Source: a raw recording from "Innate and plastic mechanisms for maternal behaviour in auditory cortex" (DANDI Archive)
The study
The authors image calcium in excitatory or inhibitory neurons of the auditory cortex of female mice while playing tones, recorded pup distress calls and calls morphed in tempo. They ask how much of the cortex's sensitivity to pup calls is innate, and how experience with pups and oxytocin shape it.

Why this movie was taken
It is one of many recordings, from a control group: pup-naive virgin females never co-housed with pups, imaged on three consecutive days to control for hearing the calls under the microscope. This is day 1, mouse NV84 (C57BL/6), in vivo. Prototypical calls, those with the most common interval between syllables, were played; sound times are not stored. One grey panel shows two-photon imaging of a calcium indicator (type not recorded) in excitatory neurons; a cell brightens as calcium rises with firing. The clip is raw frames 127-360 of 1220, about 0.26 s apart, running 0 to 58.62 s. Each frame is a running mean of 5 (1.3 s) with slight spatial smoothing, so brief events are blurred in time; fine flicker is photon noise. Contrast is fixed; motion and bleaching are not corrected. Scale and orientation are unknown. The clip was not chosen for its content and may be uneventful.

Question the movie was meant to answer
In a pup-naive female, do excitatory neurons in auditory cortex change their calcium signal while prototypical pup calls are played, and if so which cells and when?

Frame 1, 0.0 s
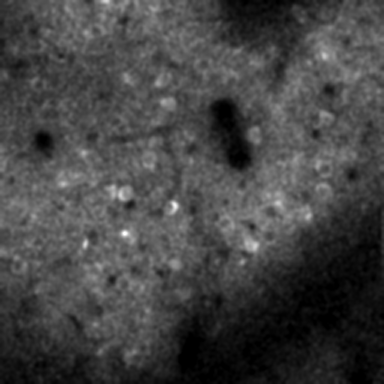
Excitatory neurons of the auditory cortex sit here in a living, pup-naive female, each loaded with a calcium indicator that brightens when spikes open voltage-gated calcium channels. Many somata appear as rings because the indicator fills the cytoplasm and is largely kept out of the nucleus. The grainy glow between them is neuropil, the pooled signal of labelled dendrites and axons. Blood vessels carry no indicator, so a large vessel beside one rounded soma, thin branches and small round cross-sections stay dark; the broad dark flank is probably a surface vessel shadowing the tissue below.

Auditory input reaches these cells through thalamic and intracortical synapses, and local inhibition normally keeps their firing sparse. The experiment asks whether prototypical pup calls, whose syllable rhythm is the cue, drive any of them before maternal experience.

At this moment most somata are barely brighter than the neuropil, which suits low firing. A few stand out: a crescent-bright cell below the vessel, a filled cell touching a neighbour, and a compact bright spot further down. One frame cannot tell whether these are firing, hold more indicator, or are chronically calcium-loaded, as filled nuclei can suggest in other preparations. Only a rise and decay over the coming seconds would show activity, and without sound times, even that could be spontaneous.

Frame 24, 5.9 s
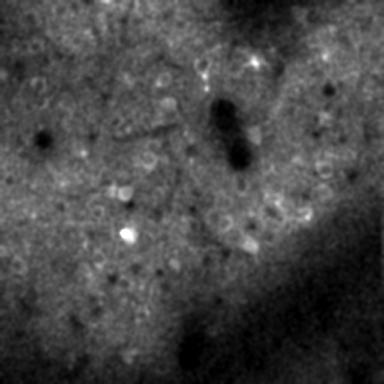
A few excitatory neurons take turns firing while most of the population stays quiet. The crescent-bright cell sinks into the neuropil within about 1.5 s, so it was caught at the end of a calcium transient: spiking had stopped and calcium was being pumped out and buffered. The compact spot fades until about 3 s, then surges by 4.9 s and fills out into a whole soma by 5.9 s, probably because a burst of spikes loaded the cell body faster than it could clear calcium.

Another cell, near the upper dark region, lights up by 3.8 s, peaks at about 4.4 s and loses roughly half of that rise by 5.4 s before brightening again, which suggests two closely spaced bursts. From 5.4 s a ring-shaped soma above the vessel appears with bright beads beside it, perhaps its dendrite; unlabelled vessels hold their outlines meanwhile, so a brief calcium rise is the simpler reading. The touching pair holds steady, favouring high indicator content or sustained calcium over a discrete response.

These staggered onsets, without an abrupt neuropil rise, suggest sparse firing rather than one shared volley. Without sound times, call-driven and spontaneous activity remain indistinguishable.

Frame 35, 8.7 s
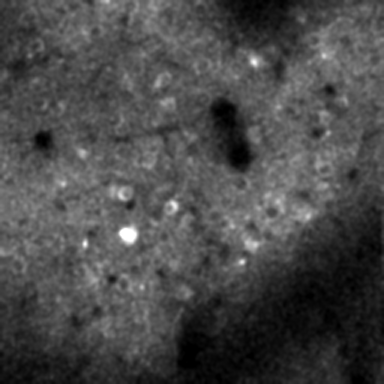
Two strong bursts give way to a shared event: several excitatory cells begin to light up together around 8.5 s. Before that, the neuron near the upper dark region has a second, larger peak at about 6.9 s and then dims steadily to 8.7 s, the course expected when a burst ends and pumps and buffers clear calcium. The compact soma stays near the top of the display range throughout, probably through continued spiking or slow clearance, though clipping hides any modulation. The ringed soma and its beads fade by about 6.9 s, a very brief calcium rise if it was one.

At 8.7 s a ringed soma brightens below and beside the touching pair, in the position of the crescent-bright cell that was fading at the start, so the same neuron is probably firing again. A spot by the lower dark flank and a soma farther down that flank rise with it. Neuropil across most of the field is several percent brighter too. The touching pair, capillaries and other rings keep their shapes, so shared synaptic drive explains this better than a focus shift. Whether a call supplied that drive cannot be told from one event.

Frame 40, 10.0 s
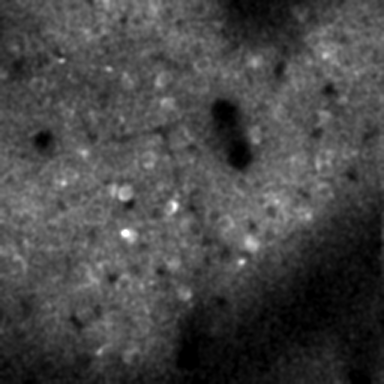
A small ensemble of excitatory neurons fires together, and the neuropil around it brightens briefly. The ringed soma beside the touching pair, the spot by the lower dark flank and a soma farther down that flank, with a process, peak within about 0.3 s of one another at 9.2-9.5 s. Paired puncta at the upper left, probably neurites or boutons, peak at about 9.7 s. Neuropil over much of the field rises by roughly 5-10% above background, peaking at 9.2 s, as expected if many labelled dendrites and axons receive or carry a common input. All of these fall together by 10.0 s.

A focus shift would have altered unlabelled capillaries and quiet ringed cells at least as much, yet they look the same before and during the event. So this is probably a brief shared volley within an otherwise sparse population.

The compact soma's earlier burst has meanwhile ended. Its body leaves the display ceiling from about 9.2 s and is much dimmer by 10.0 s, while one side stays very bright. That core resembles the compact spot seen at the start, so it may be a second cell or a calcium-loaded part of the same one. The neuron near the upper dark region keeps sinking.

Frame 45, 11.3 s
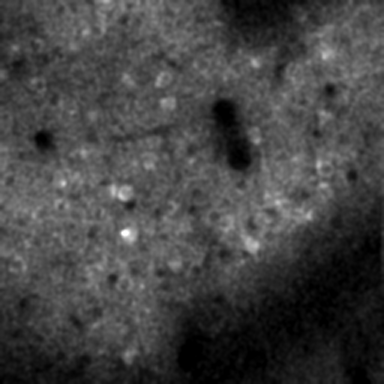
The shared volley ends and its ensemble clears calcium together. The ringed soma beside the touching pair loses about half its rise by 10.2 s and is close to neuropil level by 11.3 s. The upper-left puncta, the spot by the lower dark flank and the soma below it fade over the same second, and a short neurite near the bottom of the field brightens at 9.7 s and is gone by about 11 s. These cells fade faster than the compact neuron or the one near the upper dark region did, which suggests only a few spikes each rather than a long burst. Neuropil also falls, to a level slightly below the one before the event; reduced input or a brief wave of inhibition could do this, but slow brightness drift could too.

Unlabelled vessels and the touching pair hold their outlines through the fade, so this is calcium removal rather than tissue leaving the imaged plane.

The compact soma keeps a core near the display ceiling, while its body dims slowly. This favours slow clearance or high indicator content in the core. No new soma begins firing. The joint rise and fall looks like a response to common input, but a single volley cannot say whether a call or internal cortical activity caused it.

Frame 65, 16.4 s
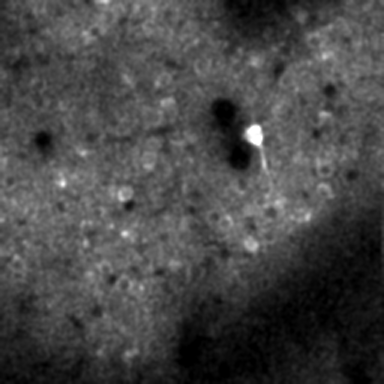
One excitatory neuron beside the large vessel now fires strongly, the clearest activity so far. Its soma is a faint disc through 15.6 s, then reaches the display ceiling by 16.4 s, and a process below it lights up along its length. Probably a spike burst opened calcium channels in the soma and, as spikes back-propagated, in a dendrite. Nearby vessels and ringed somata barely change, so movement alone is a poor explanation.

The neuron near the upper dark region also has another, slower transient, rising to about 13.1-13.8 s and nearly gone by 15.6 s. A compact spot up and to the side of the touching pair, possibly a small soma or a thick neurite, brightens twice, at 13.3 and 15.4 s, and a smaller punctum below it flares at 15.4 s. None of these peaks coincides with the vessel-side burst.

The compact core brightens slightly near 12.8 and 15.4 s, then drops, and its adjoining soma sinks into the neuropil, so constant high indicator content now looks less likely: falling calcium explains it better.

The neuropil changes little, so this is sparse, staggered firing unlike the joint event near 9 s; whether a call triggered any of it is unknown.

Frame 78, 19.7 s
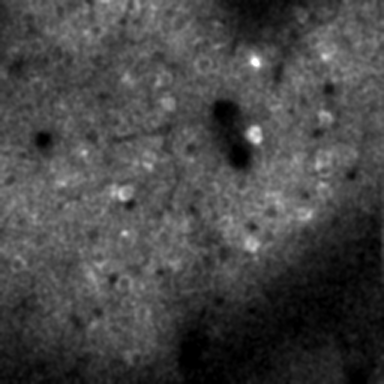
The burst in the neuron beside the large vessel ends, and its calcium clears over about two seconds. Soma and process are brightest at about 16.9-17.4 s, when a fainter process also shows on the opposite side. The main process then thins out by 17.9 s and is almost gone by 18.7 s, while the soma leaves the display ceiling only around 19.2 s. That order is expected if the process is a dendrite: a thin neurite has more pump-bearing membrane per volume than a soma. By 19.7 s the soma has a dimmer interior, probably the indicator-poor nucleus that clipping had hidden.

As this cell declines, the neuron near the upper dark region fires again, jumping from faint at 17.9 s to very bright by 18.7 s and staying high.

The ringed soma and its partners that rose together near 9 s stay at rest throughout. The touching pair changes little, and the neuropil stays nearly flat: two neurons firing in succession, with no visible population volley.

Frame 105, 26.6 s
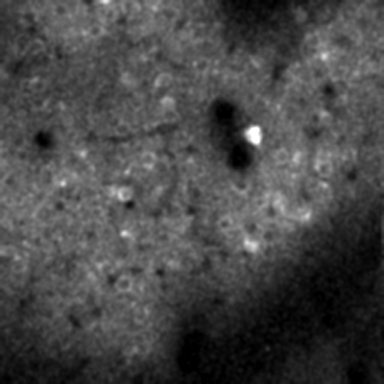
The excitatory neuron beside the large vessel fires again while most of its neighbours stay quiet. Its calcium falls to a low by 22.0 s, rises modestly by 23.0 s and sinks again by 24.3 s, probably reflecting a few extra spikes. A much larger burst then drives the soma to the display ceiling by about 25.1 s and relights the process below it. By 26.6 s that process has faded while the soma stays bright. This repeats the earlier order and strengthens the dendrite reading, while the steady vessel argues against a focus shift. The two large transients begin about 9 s apart, but without sound times two events cannot establish call-locking.

The compact neuron below the touching pair also fires: its core jumps close to the display ceiling by 22.5-23.3 s, a faint body appears beside it, and both are fading by 24.6 s. A soma cut by the upper field edge lights up from 22.3 s, peaks at 23.3 s and decays over about 2 s; the tissue does not slide at that time, so this is probably its own calcium transient. The neuron near the upper dark region clears its calcium over several seconds, nearing neuropil level by 24.3 s.

Three somata thus rise within about a second near 23 s, but neuropil barely changes, so there is no sign of a broad volley.

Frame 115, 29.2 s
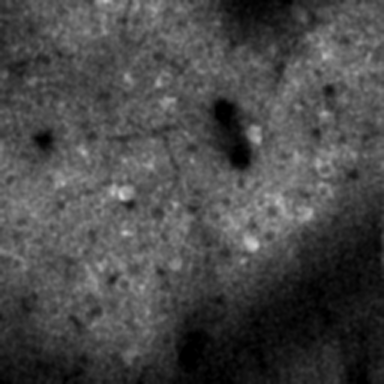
The excitatory neuron beside the large vessel has stopped its burst and is clearing calcium, while no other soma clearly starts firing. Its soma is still bright, near the display ceiling, at 27.1 s, drops clearly below it by 27.9 s and is only modestly brighter than neuropil by 29.2 s. This roughly two-second fall matches its earlier large transient, as expected if pumps and buffers remove calcium with little new spiking.

Neuropil over much of the field, however, brightens by about 5% between 26.6 and 27.9 s, returns to its earlier level, and starts to rise again at 29 s. Small puncta around the touching pair flare at about 27.1-27.6 s. Unlabelled vessels keep their outlines, so a brief increase in activity of many fine dendrites and axons is more likely than a change of depth, although slight brightness drift cannot be excluded. The ringed soma that fired with its neighbours near 9 s stays quiet through the first rise and is only beginning to brighten at 29.2 s. A neuropil rise without matching somata is what weak synaptic input would give, if it brought few cells to threshold.

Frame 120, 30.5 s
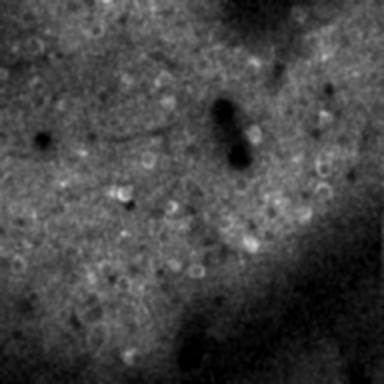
The small ensemble that fired together near 9 s is active again, more weakly. The ringed soma below and beside the touching pair brightens from 29.2 s, peaks at about 30.0 s and is fading by 30.5 s. The spot by the lower dark flank peaks at about 29.9 s and the soma farther down that flank rises slightly with them. The upper-left puncta do not clearly take part. Neuropil across much of the field peaks at about 29.6 s, some 5-8% above the level just before and after it.

Unlabelled capillaries and quiet ringed cells keep the same sharpness, so common input to these neurons explains the event better than a change of imaged depth. It follows the first joint event by about 20.5 s. A sound repeated on a fixed schedule could produce such a recurrence, and so could spontaneous cortical events.

As the ensemble fades, another ringed soma, nearer the lower dark flank, emerges at about 30.0 s and is brightest at 30.5 s, and a spot near the upper dark region brightens, perhaps the neuron that fired there earlier. The vessel-side neuron stays low with no new burst.

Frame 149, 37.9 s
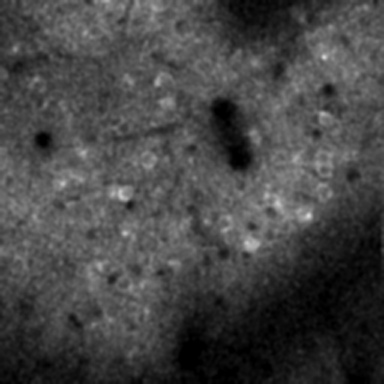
A compact excitatory neuron below the touching pair fires the main burst of this interval. Its small bright core rises slightly by 31.7 s, then nears the display ceiling by 32.5 s while a dimmer cell body appears beside it and peaks at 33.3 s. The body is nearly gone by 34.3 s, but the core takes until about 37 s to approach its starting level. The touching pair and adjacent dark vessel profile persist, so movement alone is unlikely. This is probably the early core-plus-soma cell; the core responds too, so it is not just indicator-rich debris. Its slower fall could mean slower calcium clearance, or simply a brighter structure fading later.

The neuron near the upper dark region peaks around 31.5 s, supporting renewed firing, though a smaller rise lingers beyond 34 s. The ringed soma beside the pair returns to rest by about 31.7 s and the other ring, nearer the flank, fades by about 31 s; both had risen and fallen within two seconds, as brief calcium transients would. Neuropil dips about 4% below its usual level near 31.5 s, then recovers by 33 s. A punctum below and beside the ringed soma flares at 36.4 s. The vessel-side neuron stays quiet, and no shared volley occurs in this interval.

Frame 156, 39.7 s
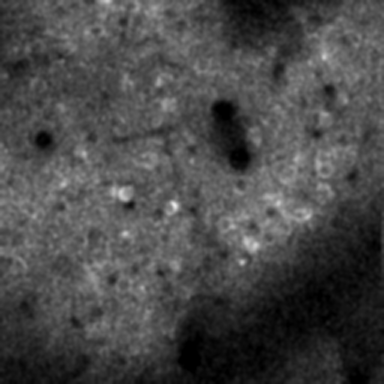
The small ensemble begins to fire together a third time. The ringed soma beside and slightly below the touching pair emerges from about 39.2 s and is very bright on one side by 39.7 s, and the spot by the lower dark flank and the soma below it rise with it. Neuropil over much of the field climbs by a few percent from 38.5 s. The same cells and spot were coactive near 9 s and, more weakly, near 30 s.

The touching pair, the large vessel, the capillary branch and quiet ringed cells keep their positions and sharpness, so renewed calcium entry explains this better than the tissue moving to another depth. The interval since the previous joint event is about 10 s, half the 20 s between the first two. That spacing would fit input arriving on a regular schedule with one cycle missed, though the sound times are not stored and a slow spontaneous rhythm could look alike.

The compact neuron below the pair stays near its resting level and the vessel-side neuron stays quiet, so the volley reaches only a few of the visible somata.

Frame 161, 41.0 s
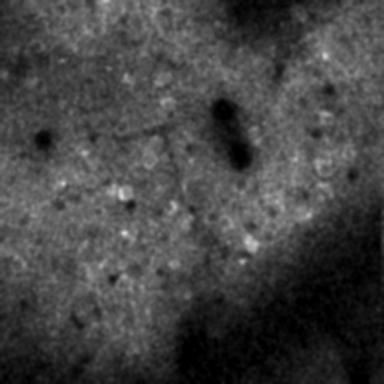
The ensemble's third joint transient peaks and starts to clear. The ringed soma is brightest around 39.9-40.4 s and has lost more than half its rise by 41.0 s. The spot by the lower dark flank and the soma below it peak at about 40.2 s, and the upper-left puncta at 40.4 s; all are fading by 41.0 s. Neuropil peaks at 40.0 s, roughly 5% above its surroundings in time, and falls with them.

The rise and fall each take about a second, as brief as in the earlier joint events and much shorter than the bursts of the vessel-side neuron. A few spikes per cell, blurred by the 1.3 s averaging, would give this shape. Because the same soma, spot and puncta peaked together near 9.5 s, they probably share an input or belong to connected cells; some of the puncta could be neurites of one active neuron. Unlabelled vessels stay sharp, so a change of depth is not needed.

The compact core brightens slightly at the end, too little to call firing, and the vessel-side neuron stays quiet. The event is broad in the neuropil but sparse in somata, which is what weak common drive would produce.

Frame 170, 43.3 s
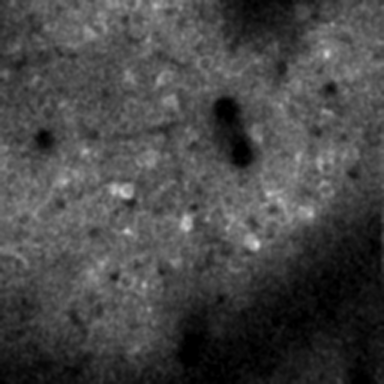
A short stretch of neurite between the large vessel and the lower dark flank flares, probably a brief dendritic or axonal calcium event. It appears by 41.5 s, stays very bright to 42.5 s and is almost gone by 43.0 s, and no attached soma brightens in this plane; its parent cell may lie above or below. Most of the flare comes before the tissue starts to move. A separate punctum, the one that flared near 36 s, lights by 41.7 s, peaks near 42.5 s and fades too; its return at the same spot favours an active bouton or dendrite.

As they fade, an excitatory soma just below the earlier ringed cell emerges at 42.5 s and brightens to 43.3 s, perhaps beginning a transient. From about 42.5 s the whole field slides sideways by one to two picture elements, a small brain movement, and contrast drops briefly, so focus may change as well and this rise is less certain.

The compact core has a small rise, with a hint of body signal, peaking at about 41.7 s, then dims to rest. The ringed soma and its partners finish clearing calcium by about 42 s. Neuropil first dips, then recovers, with no new volley.

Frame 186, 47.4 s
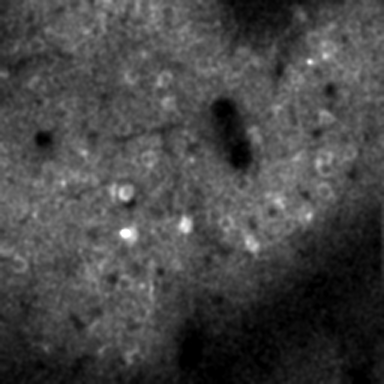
Three excitatory neurons fire in overlapping succession. The soma that emerged near 42.5 s reaches the display ceiling by 44.0 s and lights a process on its vessel-facing side, so the transient I hedged on was real. Probably a spike burst loaded the soma and, by back-propagation, a dendrite. The process shortens by 45.3 s and the soma is much dimmer by 46.1-46.6 s, again neurite before soma as calcium clears; a second rise to 47.4 s suggests more spikes.

The touching pair's larger cell, steady until now, brightens sharply at 44.3 s, peaks at about 45.1 s and is mostly back by 47.4 s. Its rim and centre rise together by about a third, far beyond its usual fluctuation, so this is its own transient.

By 47.4 s the compact neuron below the pair has jumped from a quiet core to a saturated core with a dimmer body beside it, repeating its 33 s pattern.

Scattered puncta flare together around 45.3-46.1 s and mostly fade by 46.6 s; another, at the far side of the field, peaks at 47.1 s. Boutons of a shared axon are possible, though the field is still sliding back after its small sideways movement. Neuropil rises about 3% near 44 s. This cluster of activity accompanies a brain movement, so arousal or body movement may contribute, probably alongside ordinary sparse firing.

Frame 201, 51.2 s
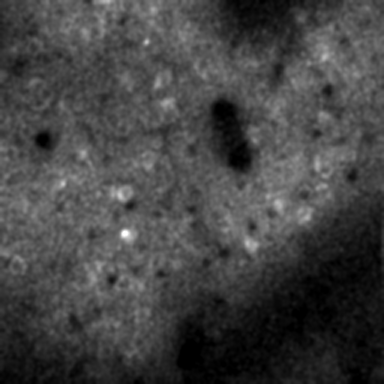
The compact neuron below the touching pair finishes its burst, and it and the other recently firing excitatory cells then clear calcium. Its body brightens further and merges with the saturated core at 48.1 s, then falls sharply by 49.1 s, while the core shrinks slowly and is still bright at 51.2 s. This repeats the 33 s order, strengthening the idea that spikes load core and body together. The core's lag may reflect slower clearance, or a brighter structure taking longer to fade from saturation.

The neighbouring soma, whose rise at 47.4 s probably reflected extra spikes, declines steadily, reaching near-neuropil level by 49.1 s and merging with it by about 50.7 s. The pair's larger cell also returns to its usual level by about 48.5 s. The pair and nearby vessel stay in place through these falls, so calcium removal explains them better than movement.

Late on, the thin vessel branch and the ringed somata near the dark flank blur together, probably from a slight focus shift. Neuropil is about 3% brighter near 50 s, but the ringed soma and flank spot that shared the earlier joint events do not fire. No new soma clearly fires, so if common input arrived it was too weak to recruit them.

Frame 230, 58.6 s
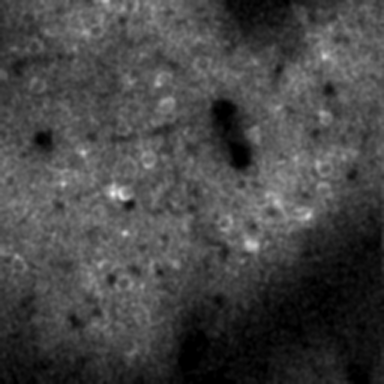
The excitatory population settles back into mostly quiet activity as the compact neuron completes its calcium clearance. Its body is almost gone by 52.5 s, and its core returns to a small, modest spot by about 54-55 s, again body before core. Thin unlabelled vessel branches and ringed somata sharpen together from 52.5 s, so renewed focus, rather than shared firing, probably explains the newly distinct rings.

Two brief signals are ambiguous. Paired puncta above the large vessel flare at 52.5 s and are gone by 53.8 s, and a ringed soma at the field's edge is bright only around 56.3-57.6 s. Local calcium or passage through the plane could produce either.

At 58.6 s the touching pair's smaller member brightens sharply while nearby vessels and the compact core hold steady. This may be the start of a transient, but the clip ends before any decay can test it.

Overall, this pup-naive female's cortex shows two kinds of activity: single neurons firing in staggered bursts, and a small ensemble that fired together near 9, 30 and 40 s with a brief, modest neuropil rise. The joint events fall on multiples of about 10 s, which suggests a repeated stimulus, but without sound times none can be assigned to calls.

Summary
Excitatory neurons in auditory cortex receive thalamic and intracortical input, and their firing is sparse; in awake rats, sounds typically drive high rates in under 5% of neurons at any instant (PMC2214813). Spikes admit calcium, which the indicator reports; buffers and pumps then return it toward rest over seconds.

Two kinds of activity appear here. First, single cells fired in staggered bursts. The neuron near the upper dark region was active at about 4-9, 13-14, 18-22 and 31.5 s. The vessel-side neuron burst from 16.4 and 25 s, lighting a probable dendrite both times. The compact neuron below the touching pair fired at 5-9, 23, 33 and 47-48 s. A neighbouring soma peaked around 44.5 s and the pair's larger cell at 45 s.

Second, a small ensemble fired together near 9.3, 30 and 40 s: a ringed soma beside the touching pair, a spot by the lower dark flank and a soma below it, with upper-left puncta at the first and last. The ringed soma was already fading at 0 s. Neuropil over much of the field rose briefly by about 5-10% each time. Vessels and quiet cells did not change with these events, so a depth shift is an unlikely cause. Real movement was small: a sideways slide of up to two picture elements at 42.5-48 s and slight blurring near 51-52 s.

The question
Probably yes, for a small ensemble, but not proven. Individual excitatory neurons in this pup-naive female change their calcium signal during the recording. The staggered bursts show no common schedule and may be spontaneous. The ensemble is the best candidate for a call response: its joint events fall on multiples of 10.2 s (about 9.3, 30 and 40 s), skipping about 19.5 and 50 s. A 10.2 s cycle, 40 raw frames, is also the strongest rhythm shared by the neuropil signals across six recordings of this dataset, and it is very clear in one that played frequency sweeps, at the same place in the cycle. That suggests a repeated sound presentation, though it remains an inference because sound times are not stored. Neuropil also rose off this schedule, near 27 and 44 s, so not every rise follows it.

A response in a naive female would not be surprising: pup ultrasonic calls increased activity-dependent labelling of auditory cortical neurons in naive mice in another study (PMC5830453). Inhibitory or very brief responses could be hidden by averaging and clipping.

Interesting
1. The same ensemble fired on some cycles and not others, and more weakly at 30 s. Other work reports that repeats of one sound activate differing ensembles (PMC12685297). I am fairly confident of the coactivity and of the missing cycles, less that sounds caused it. Stored sound times and motion-corrected traces from all 1220 frames would test it.

2. The vessel-side neuron's process faded before its soma after both large bursts, and the 44 s cell did likewise. Dendrites may clear calcium faster because they have more membrane per volume. I am moderately confident of the order, less of the cause, since clipping prolongs the soma's apparent peak. Faster, unclipped imaging with a structural marker would test it.

3. The compact neuron's small core outlasted its dimmer body at 33-37 and 48-54 s. The core could be a calcium-loaded compartment, a second cell, or simply a brighter structure fading later. The repeat is fairly secure, its meaning is not. A depth stack and separate normalized traces would distinguish these.

